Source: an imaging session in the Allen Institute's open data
# An hour of new pictures shifts the work among inhibitory cells in visual cortex

When this mouse was shown a new set of pictures, about sixty inhibitory neurons in its visual cortex lit up within seconds. They then lost more than half of that rise over twenty minutes, although the same pictures kept coming. A smaller, mostly deep group started weakly and doubled its response within minutes. A third group, a third of all the cells, was most active when there was nothing to see.

A film at the end of the session brought out a similar division in half a minute. The population surged, then sank below its level on a blank screen, and a deeper minority kept responding. In this patch of cortex, which inhibitory cells were active depended on how long the stimulation had been going on, as well as on what was shown.

## The circuit and the experiment

Inhibitory neurons in the cortex come in a few families. Parvalbumin cells inhibit the cell bodies of excitatory neurons, and somatostatin cells inhibit their dendrites. VIP cells, named after a peptide they make, mainly inhibit somatostatin cells and are inhibited by them in return. Layer 1, at the surface, has its own inhibitory types. All the families carried the same calcium indicator here, jGCaMP8s, so they could be watched together but not told apart. Every family name attached to a group below is a guess.

The recording covers 75 minutes in the primary visual cortex of one adult male mouse, at eight depths from 26 to 292 µm, spanning layer 1 and layers 2/3. It holds 452 cells, with those visible at two depths counted once. Activity is given as a change in fluorescence, in percent of each cell's baseline brightness. A cell that starts far above its baseline can fall by more than 100 on this scale.

The mouse was head-fixed on a running disc. After five minutes of grey screen, natural pictures flashed for a quarter of a second every 0.75 seconds, for an hour. One picture repeated until it changed to another of eight, and a lick 0.15 to 0.75 seconds after the change earned water. On 167 occasions a flash was left out. Five more minutes of grey followed, then ten back-to-back showings of a 30-second film. In the training schedule, this is the session that replaces the practised pictures with new ones.

Repeated flashes reliably excited about 60% of the cells, judged against moments when the flash was left out, and the population began to respond within a tenth of a second. The mouse ran for 89% of the session, and ever faster. Its pupil and eye movements were not available, so arousal can be judged only from running and licking.

## Fast starters fade over twenty minutes

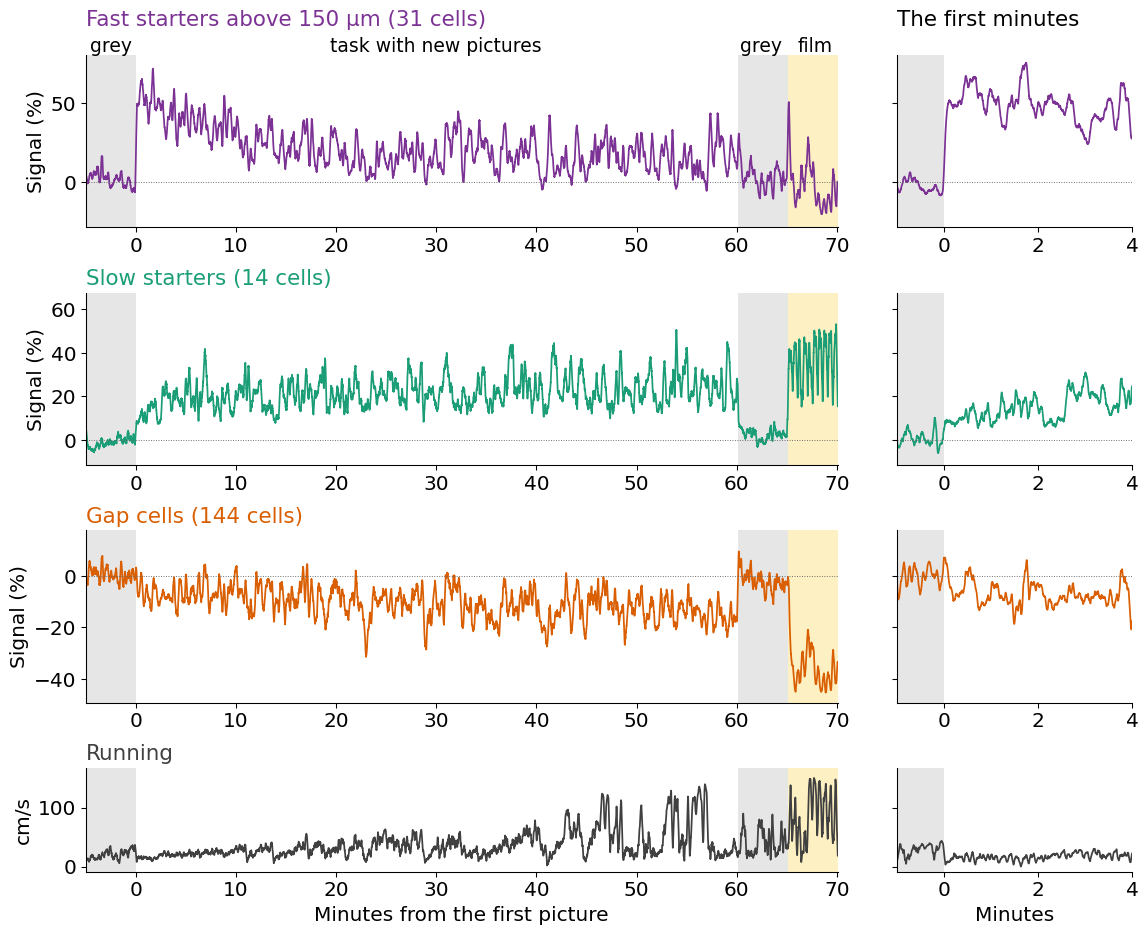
The figure follows three groups of cells through the session, each relative to the opening grey screen. In the first three minutes of pictures, 62 cells rose by more than 25%. At later points in the task, no more than eight cells made a step of that size. The other 390 cells showed no net change, because rises and falls cancelled.

Half of these fast starters lay above 150 µm, as did about half of all cells. The upper ones rose by 51% on average, then decayed with a time constant of about nine minutes, to 15% in the last third of the task. Their response to each single flash shrank from 5.2% to 2.9%, while that of cells other than fast starters shrank by a third. The deeper half, most of them at 176 µm, fell from 41% to 22%. The difference between depths is only suggestive, and 11 of the 31 upper cells kept at least half of their rise.

Running does not explain the fading. The mouse slowed when the task began, and at matched speeds the upper group still fell from 49% to 17%. Bleaching does not explain it either. Single cells drifted in brightness between the two grey screens, but the group's average stayed within about 2%, and its steadiest half still faded from 52% to 21%. The start of the film drove the group straight back up by 49%. The surrounding mesh of fine processes, the neuropil, rose only 7% when the pictures began.

Other work shows that new pictures drive VIP cells in this task, whereas familiar ones suppress them (Garrett and colleagues, 2020, eLife). The upper fast starters may be VIP and layer 1 cells losing a novelty-related input, and if so this session gives the speed of that loss. But they also answered the start of the film, which the mouse had probably seen on earlier days. They may therefore signal any abrupt change of circumstances, or the arousal that comes with it.

## Slow starters take minutes to join in

The closing film kept 53 cells strongly active. Fourteen of them, between 128 and 258 µm deep, gave almost no extra response to its first showing. They followed its scenes faithfully, with a median correlation of 0.91 between averages of alternate showings, and 0.90 after allowing for running.

An hour earlier, these same cells had been slow to take up the new pictures. They stood 11% above grey in the first minute, 21% between minutes four and ten, and 24% in the last 35 minutes. Picture for picture, 13 of the 14 were weaker at the start than later, and the rise survived matching for speed. They were not alone. Of the 39 other cells driven by the film, about half were fast starters and faded, while the rest also grew, from 8% to 17%.

Slow starters cared little about a change of picture. They gave 9.0% to a changed picture and 7.8% to a repeat, where the upper fast starters gave 9.2% and 3.2%.

Somatostatin cells in layer 4 are known to grow more active as a stimulus becomes familiar over days, while parvalbumin cells grow less so (Hayden and colleagues, 2021, Journal of Neuroscience). A reasonable guess is that the slow starters are somatostatin cells, held down at first by the fast starters. The timing fits only loosely, because they had made most of their gain while the fast starters were still strongly active. The group is also small, and its boundary was drawn after seeing the data.

## Cells that answer a missing picture prefer a blank screen

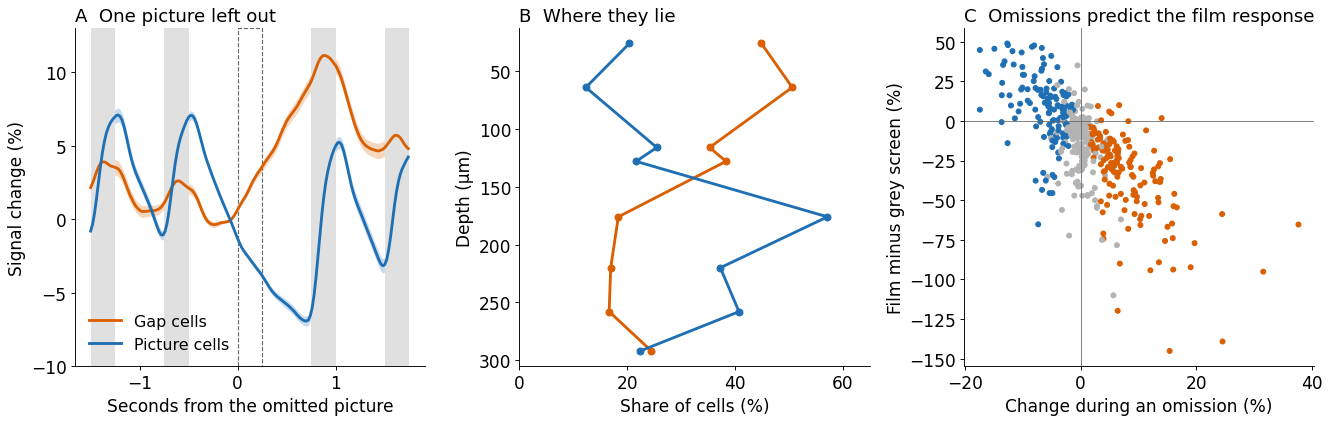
When a flash was left out, 144 cells (32%) climbed through the gap, by 8% on average. These are the gap cells. Another 129, the picture cells, fell by 6% (panel A, where grey bars mark flashes). The division was stable, with a correlation of 0.93 between cells' responses to alternate omissions. The climb was just as large when the mouse held its speed and did not lick, and it was more than four times that of the nearby neuropil.

Gap cells made up 43% of the cells above 150 µm and 19% of those below. Picture cells had the reverse distribution, at 19% and 39% (panel B). Only three of the 62 fast starters were gap cells.

The climb looks like a signal that an expected picture has failed to arrive, but three observations favour something simpler. First, the cells were already turning upward when the picture was due. Second, 107 of the 144 were more active on the opening grey screen, before any flashes, than during the task. Third, when the flashes ended, 131 of them rose, by about 15% on average. They were still 11% up in the last two minutes of grey, long after a flash could have been expected.

Across all cells, the response to one omission predicted the response to the end of the task, with a rank correlation of 0.72. It also predicted suppression by the film, with a correlation of −0.68 (panel C). The film relation held within every depth.

Gap cells thus behave as if visual stimulation holds them down and a pause releases them. Their small bump at each repeated flash is mostly this recovery being cut short. They rose by 1.6% during a flash, but by 2.4% over the same interval when it was left out. A changed picture did excite them briefly, before pushing them lower still. VIP cells are known to prefer weak contrast, opposite to somatostatin cells (Millman and colleagues, 2020, eLife). Electrical recordings in this task also found that firing in visual cortex ramps straight through an omission, with no separate response to it (Nitzan and Buzsáki, 2025, Science Advances).

One result leaves room for experience. The climb was only 2.3% over the first ten omissions, in the first four minutes, and 8.4% afterwards, a gain that survived matching for speed. Garrett and colleagues found little omission activity in VIP cells with new pictures. If the weak start here is the same state, it lasted only minutes.

## The film brings one surge, then suppresses most cells

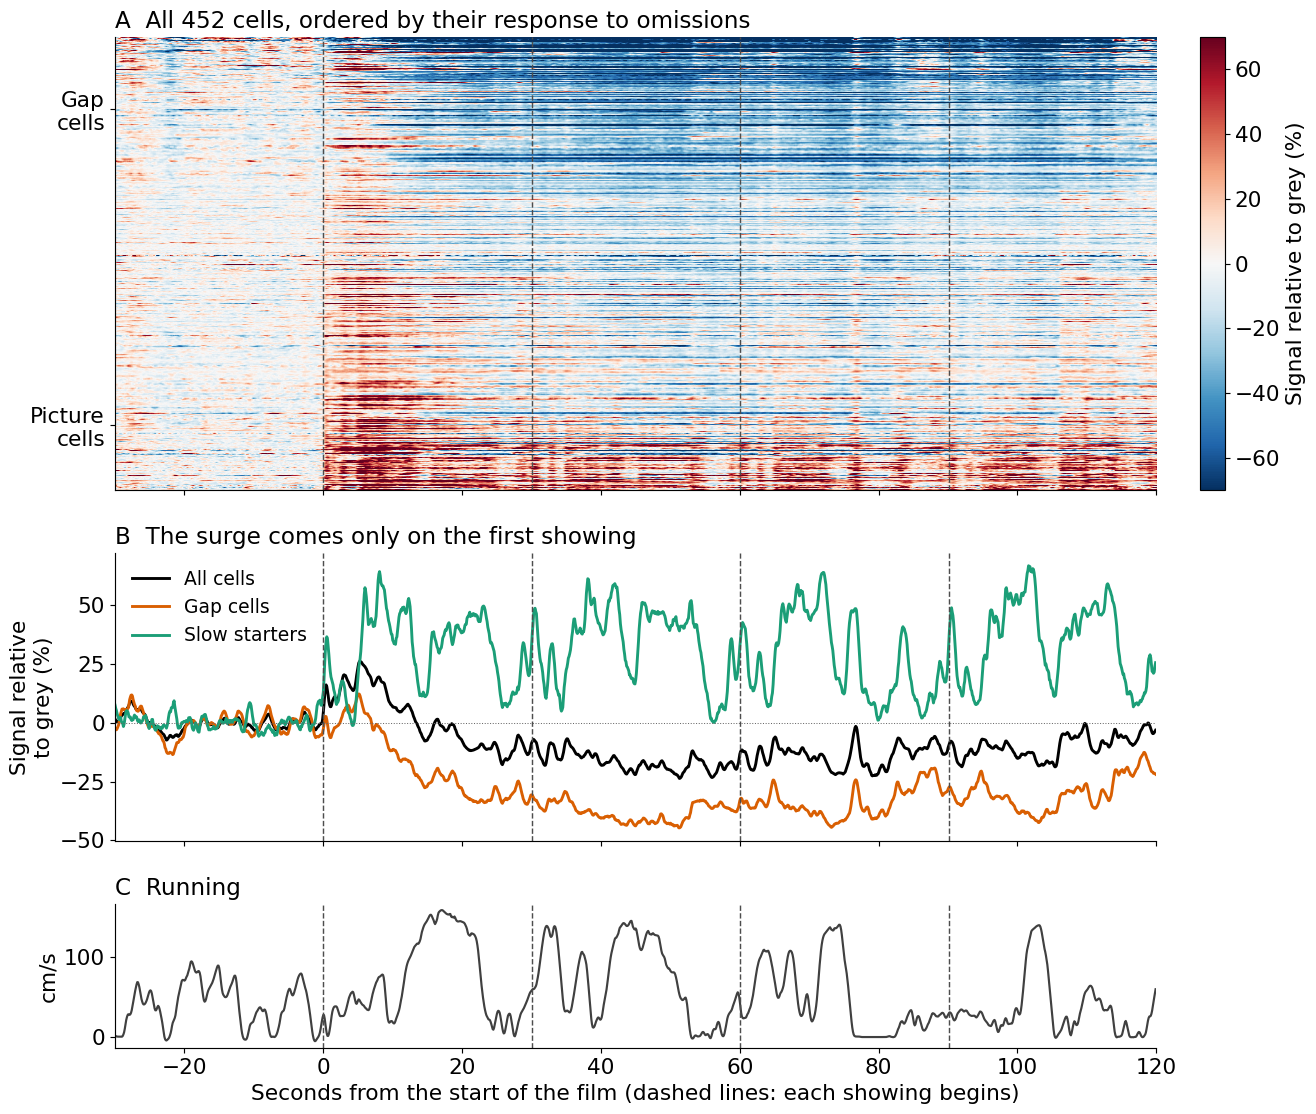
The start of the film produced the highest sustained population activity of the session, by a small margin. Over its first ten seconds the average cell stood 17% above its level on grey. About three quarters of the cells rose, though the gap cells as a group barely did. Activity peaked after about five seconds and was back at the grey level by about thirteen.

On the nine later showings, the same frames left the average cell 11% below grey. For 366 of the 452 cells, the opening of the first showing beat that of all nine others. The mouse averaged 43 cm/s at the start of both the first and the tenth showing, yet only the first brought a surge.

From the second showing on, 72% of the cells were less active than on a blank screen. They included 138 of the 144 gap cells, a group that fell by 34%, and 47 of the 49 cells at the shallowest depth. Only 53 cells stayed more than 15% above grey, and 42 of those lay below 150 µm.

This happened during the fastest running of the day. The mouse even sped up and slowed down at the same points in the film from one showing to the next. But the population's fall was 13 to 14% whether it was moving slowly or sprinting. The neuropil dimmed a little around both rising and falling cells, so a general dimming cannot account for the split.

A plausible mechanism is that excitation arrives at full strength after five minutes of grey and adapts within seconds. The deeper cells that keep following the film would then dominate and suppress the superficial ones. There was only one film onset, so adaptation cannot be separated from startle.

## Inhibitory cells register changes that earn no reward

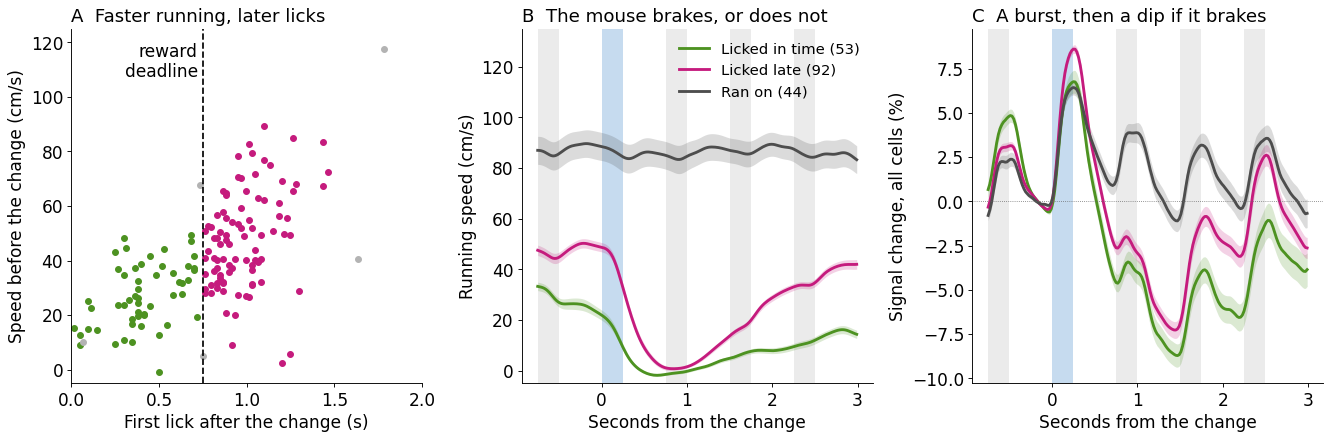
By the task's rules the mouse did badly, catching 53 of 242 changes (22%). It licked in time after 6 of 37 sham changes (16%), in which the picture stayed the same, so many catches were probably guesses. Yet it noticed changes, cutting its speed by more than half after 68% of them, against 24% of shams (panel B shows the braking). It licked just too late, between 0.75 and 1.5 seconds, after 92 changes (38%), against 22% of shams.

The faster it was running, the later it licked (rank correlation 0.60, panel A). It caught 31 of 59 changes when moving below 30 cm/s and none of 73 above 60 cm/s. Many misses were probably failures to stop in time, though fast running may also mark lost interest.

The inhibitory population responded to a changed picture about twice as strongly as to the preceding repeat, 6.7% against 3.1%. The response was reliably larger in 246 cells and smaller in five. This burst needed neither a lick nor a reward (panel C, where the blue bar marks the change). It measured 6.0% with timely licks and 5.7% on 44 changes that the mouse ran straight through. Before late licks it was reliably larger, at 7.4%, even allowing for picture, speed and time in the session.

The likely source is sensory. A different picture would recruit excitatory inputs that repetition has not worn down, and inhibitory cells would pool them. The extra before late licks could mark changes that were better seen, or the start of hard braking.

## Stopping to lick turns inhibitory cells down

What followed the burst depended far more on behaviour. Between 1.2 and 1.5 seconds after a change, the population was 8.2% below its earlier level if the mouse had licked in time, and 6.8% below if it had licked late. If the mouse ran on, the dip was absent (0.3%). Water was therefore unnecessary. So was the lick itself, since 16 changes with braking alone gave a dip of 5.4%.

Running is known to raise the activity of all three main inhibitory families during visual stimulation (Pakan and colleagues, 2016, eLife). During the task, 83% of cells rose and fell with speed, and 5% did the reverse. The tightest coupling sat at 220 to 258 µm, where 41% of cells had a correlation with speed above 0.3, against 9% elsewhere. Much of this came from the stops to lick. Away from licks, 56% of cells followed speed, and on the grey screen only 40% did, while about 20% opposed it.

Nor were all stops alike. Away from any change, 262 stops that ended in a lick lowered the population by 5.5%. The 37 similar stops without a lick lowered it by only 1.6%, as did stops on the grey screen, which mostly lacked licks. Movement of the brain is an unlikely cause. Of 57 cells seen at two neighbouring depths, 56 dimmed at both during stops with licks, whereas a shift of focus should often brighten one view.

One guess is that switching from running to responding withdraws a shared excitatory or neuromodulatory drive, more completely than a mere pause does. Excitatory cells were not recorded, so they may have been released from inhibition or may have been falling quiet too.

## A sharp picture code with a misleading memory

More than nine in ten cells distinguished among the pictures, and the population identified the repeated picture on more than 99% of held-out flashes, where chance is one in eight. Preferences were partly shared. One picture was the favourite of 38% of cells, and another was the weakest for 35%. Neighbouring cells may draw on the same excitatory neurons, or some pictures may simply have more contrast in the region they view.

The cells also seemed to remember. On the first flash of a changed picture, their fluorescence still pointed to the old picture 96% of the time. The pattern needed six flashes, over four seconds, to move 90% of the way to its new state.

Most of this trace, however, is probably calcium lingering in cell bodies. Firing estimated from the rises in fluorescence identified the new picture on 99% of first flashes, and the neuropil had largely switched by the second. Estimated firing did still identify the repeated picture on more than a third of omissions, which could be leftover calcium or a weak real memory.

## Three unusual cells

One layer 1 cell, at 26 µm, opposed running more strongly than any other during the task, with a correlation of −0.30 with speed. It rose by 28% after rewarded changes, which could pass for a reward signal. But it also rose by 11% at stops without licking and by 8% at stops on the grey screen. It seems mainly to report that the mouse has halted.

A cell at 220 µm was an extreme case of early fading. It produced bursts of 200 to 280% during two of the eight pictures, all within the first 18 minutes, and never reached that size again in the task.

A cell at 292 µm was suppressed by every kind of stimulus. It fell with repeated flashes and even with changes, dropped by 41% during the film, and rose by 10% during omissions. A preference for blank screens thus extends to the deepest level imaged.

## What remains open

This is one mouse, with one task onset and one film onset, and no familiar pictures for comparison. The groups are convenient cuts through continuous variation, and no connection between them was measured. Molecular identification of the same cells would test the main guess, that upper fast starters and gap cells are different sets of VIP or layer 1 cells and that slow starters make somatostatin.

